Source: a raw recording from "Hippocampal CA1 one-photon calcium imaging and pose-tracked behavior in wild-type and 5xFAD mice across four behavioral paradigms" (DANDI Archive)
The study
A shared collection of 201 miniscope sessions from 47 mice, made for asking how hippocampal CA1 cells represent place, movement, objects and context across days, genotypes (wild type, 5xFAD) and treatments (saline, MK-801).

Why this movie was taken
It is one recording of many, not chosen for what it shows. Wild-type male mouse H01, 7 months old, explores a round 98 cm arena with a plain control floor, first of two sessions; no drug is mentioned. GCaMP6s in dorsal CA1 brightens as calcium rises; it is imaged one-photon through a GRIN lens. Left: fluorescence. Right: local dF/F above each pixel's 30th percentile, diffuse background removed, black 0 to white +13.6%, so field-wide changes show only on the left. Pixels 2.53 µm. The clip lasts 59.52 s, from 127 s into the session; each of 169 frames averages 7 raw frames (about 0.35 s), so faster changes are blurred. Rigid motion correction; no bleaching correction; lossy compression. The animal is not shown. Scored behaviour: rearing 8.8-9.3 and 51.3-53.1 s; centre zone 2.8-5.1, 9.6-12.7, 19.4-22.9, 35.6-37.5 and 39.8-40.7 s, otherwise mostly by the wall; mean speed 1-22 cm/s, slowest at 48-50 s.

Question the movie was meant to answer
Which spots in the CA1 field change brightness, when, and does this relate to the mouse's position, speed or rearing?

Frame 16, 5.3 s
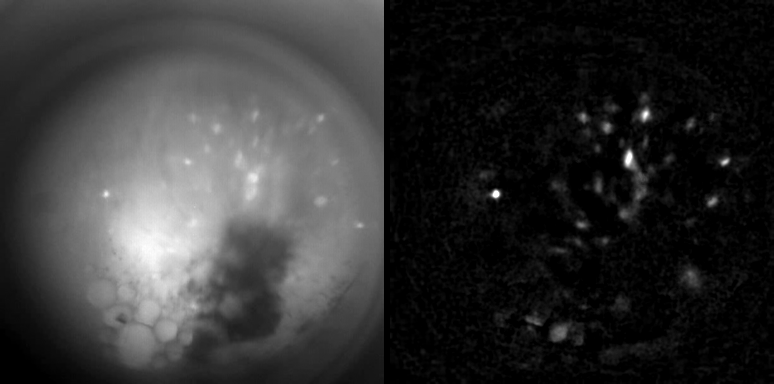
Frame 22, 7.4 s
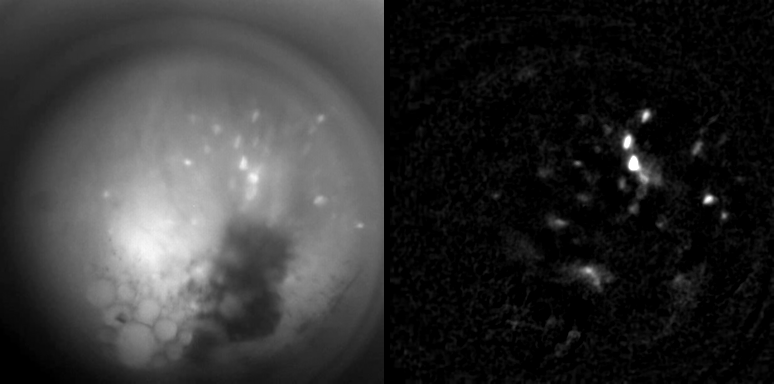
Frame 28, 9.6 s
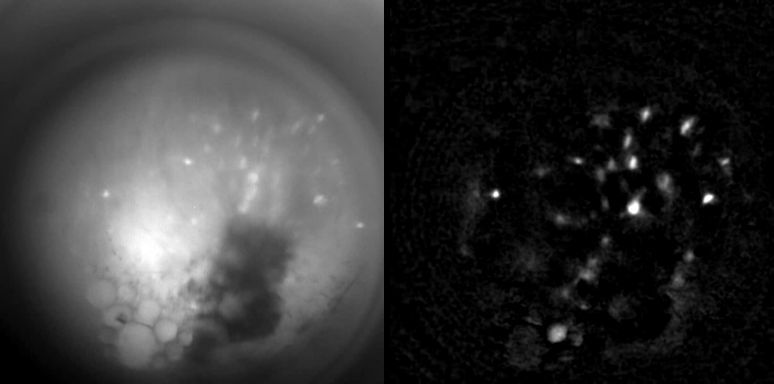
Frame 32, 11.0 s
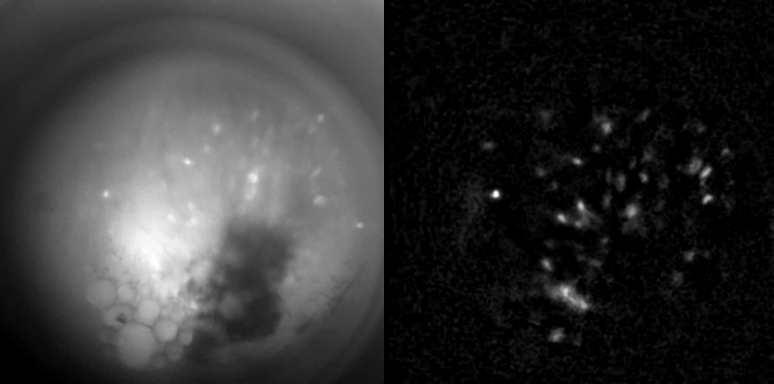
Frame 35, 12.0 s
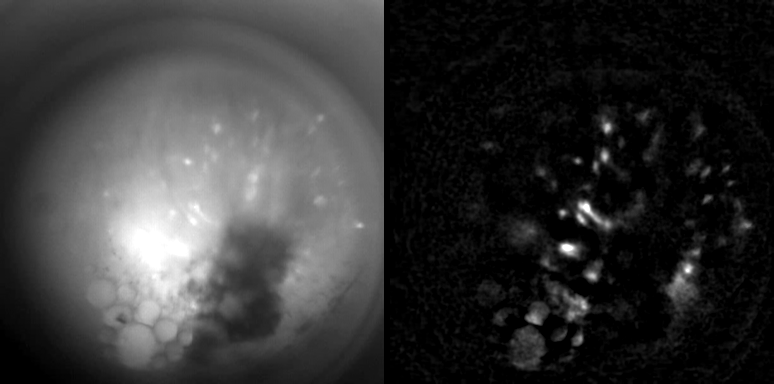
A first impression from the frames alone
Nearly the same multi-cell pattern returns after about 24 s, and similar cells follow it. The 5.0-5.3 s and 28.7-29.4 s frames match in more places than the notes recorded. Besides the elongated cell, curved band and far cell, the compact cell beside the haze, three or four upper-field spots and a spot near the lens edge light at the same positions. The follow-on also matches: about 1.5-2 s later (6.7 s and 30.5 s) the same spot above the dark region, a spot just below it and an upper-field spot are bright. After that the two episodes diverge. A repeated ordered group fits a CA1 assembly re-expressed on a similar stretch of path or heading (place sequences are established). Here the first episode falls at a centre exit and the second outside the centre, so centre/wall labels alone would miss the shared variable. Chance among many comparable frames, or a shared focus position, could also produce the match.

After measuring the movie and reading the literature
Hippocampal activity pattern returns in part after a lap
In one mouse exploring a round arena, 10 of 15 bright hippocampal spots seen at about 5 seconds lit again at about 29 seconds, after roughly 300 cm of running; this is what ordinary place cells would do if the mouse had come round to the same place, but its position was not available to check.

CA1 place cells fire in particular places, so a mouse returning to a place should light much the same cells again. Whether that happened here cannot be settled: position and heading were not available, and my substitute test, whether lags follow distance run rather than time, was inconclusive.

What is seen. The reader's main match is real. Of 15 bright spots at 5 s, 10 recur at 29 s; other windows share a median of three, 95th percentile five. It is the most similar widely separated image pair (r = 0.77), is not due to constant bright spots (0.72 with pixel means removed), and survives regression of brightness, displacement and sharpness (block r 0.67 to 0.63). It also survives removal of the lower field and far cell. A stricter ROI measure is less favourable (0.39, falling to 0.21).

The follow-on is weaker than described. Seven of 15 spots match at 6.7 and 30.5 s, more than in any other window, but eight do not, and image correlation is 0.21, vanishing after regression.

There are further recurrences. A forward path pairing 4-25 s with 28-44 s exceeds all 100 shuffles; the reversed path does not. Regressing displacement and sharpness weakens it and moves the best alignment. Of 17 separate similarity peaks, eight are 250-325 cm of running apart, against about three expected from all pairs; the four strongest lie at 283-305 cm. One circumference is 308 cm. The 27 s pattern also reappears on and off at 47-51 s, when the mouse nearly stops.

My inference is a return to similar places after about one circuit, with ordinary place coding (0.7). Against it, distance lags are no more constant than time lags across unconstrained peaks (CV 0.152 vs 0.156; p = 0.21), and the distance peak is marginal (p = 0.048) and lost under full regression. Distance or time coding and a contribution from focus remain open. "Assembly" adds no tested mechanism. The zone conflict is small, since the mouse left the centre at 5.1 s.

None of four other movies showed a lap-like ridge, although none of those mice was shown to be circling; isolated recurrences occur in all four. The claim is limited to one clip of one mouse. Averaging, background subtraction and compression would not choose the same spots twice, but without demixing "same spot" is not proved to be the same cell.

The record does not report this, and no paper was found. The nearest, PMC8775446, already shows CA1 population activity following position on a circular track. Only this instance is new.

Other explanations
1) Shared focus or brain position, about 0.1 as main cause. For: frames 14-16 are bright and sharp and bubbles light; follow-on correlation vanishes and the wider path weakens on regression. Against: the core block is unchanged (0.67 to 0.63), displacement SD is about 0.1 px or less, and brightness differs between the two episodes.
2) Distance run, elapsed time or internal sequence coding, about 0.12. Predicts a similar lag; not excluded, since distance and time lags are equally constant in the unconstrained test. The held pattern at 47-51 s is mildly against pure time.
3) Chance, about 0.03 for the core match (10 of 15 vs 95th percentile 5); much more likely for the follow-on considered alone.
4) Movement state or speed, about 0.04. Against: speed is about 10 cm/s at 27.3 s and 1 cm/s at 48-50 s, with similar patterns. H13 shows that slow states can give recurrences without running.
5) Neuropil or bubble cross-talk, about 0.01: the bubble-field spot contributes most in ROI terms, but the match remains without the lower field and far cell (0.65).
Processing: the 30th-percentile baseline, 50 px background subtraction, 7-frame averaging and compression act alike on all frames and would not select the same spots at two times; averaging blurs order below 0.35 s, and no frames are duplicated. The one-minute excerpt allows only about two circuits, so laps cannot be averaged. One-photon blur without demixing means "same spot" is not proved to be the same cell.

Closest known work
PMC8775446 (opened, passages; Sotskov et al. 2022) is nearest: freely moving mice with a CA1 miniscope on a circular track, about 19 laps in 15 min, 25% of place fields formed at the first arrival, population activity alone reconstructing track geometry. Same: CA1 population activity that repeats with position in a round environment. Differs: a track, extracted cells and tracked position; here an open arena, undemixed spots and no position. What is left as new is only this single instance in one clip, not a new phenomenon.
PMC12933062 (opened, passages): CA1 place cells in open fields are scattered in the tissue; matches the scattered co-active spots; no recurrence analysis seen in the passages.
PMC10712950 (opened, passages): rat treadmill time and distance cells; basis for the distance/time rival, different task.
PMC12712063 (not opened, abstract only): CA1 time or distance ramps in virtual reality.

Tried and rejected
First circular-shift null included wrap-around neighbours and was discarded. Distance versus time: the constrained path favoured distance, the unconstrained peaks did not, so the claim that lags follow distance was dropped. Full nuisance regression removes the distance peak and adds peaks near 0-10 vs 45-55 s; several regressors drift slowly, so it may itself create similarity. Spliced frames, constant bright spots and the bubble-field spot were rejected as causes of the core match. CNMF-E demixing, position, heading and whole-session recurrence were not possible.

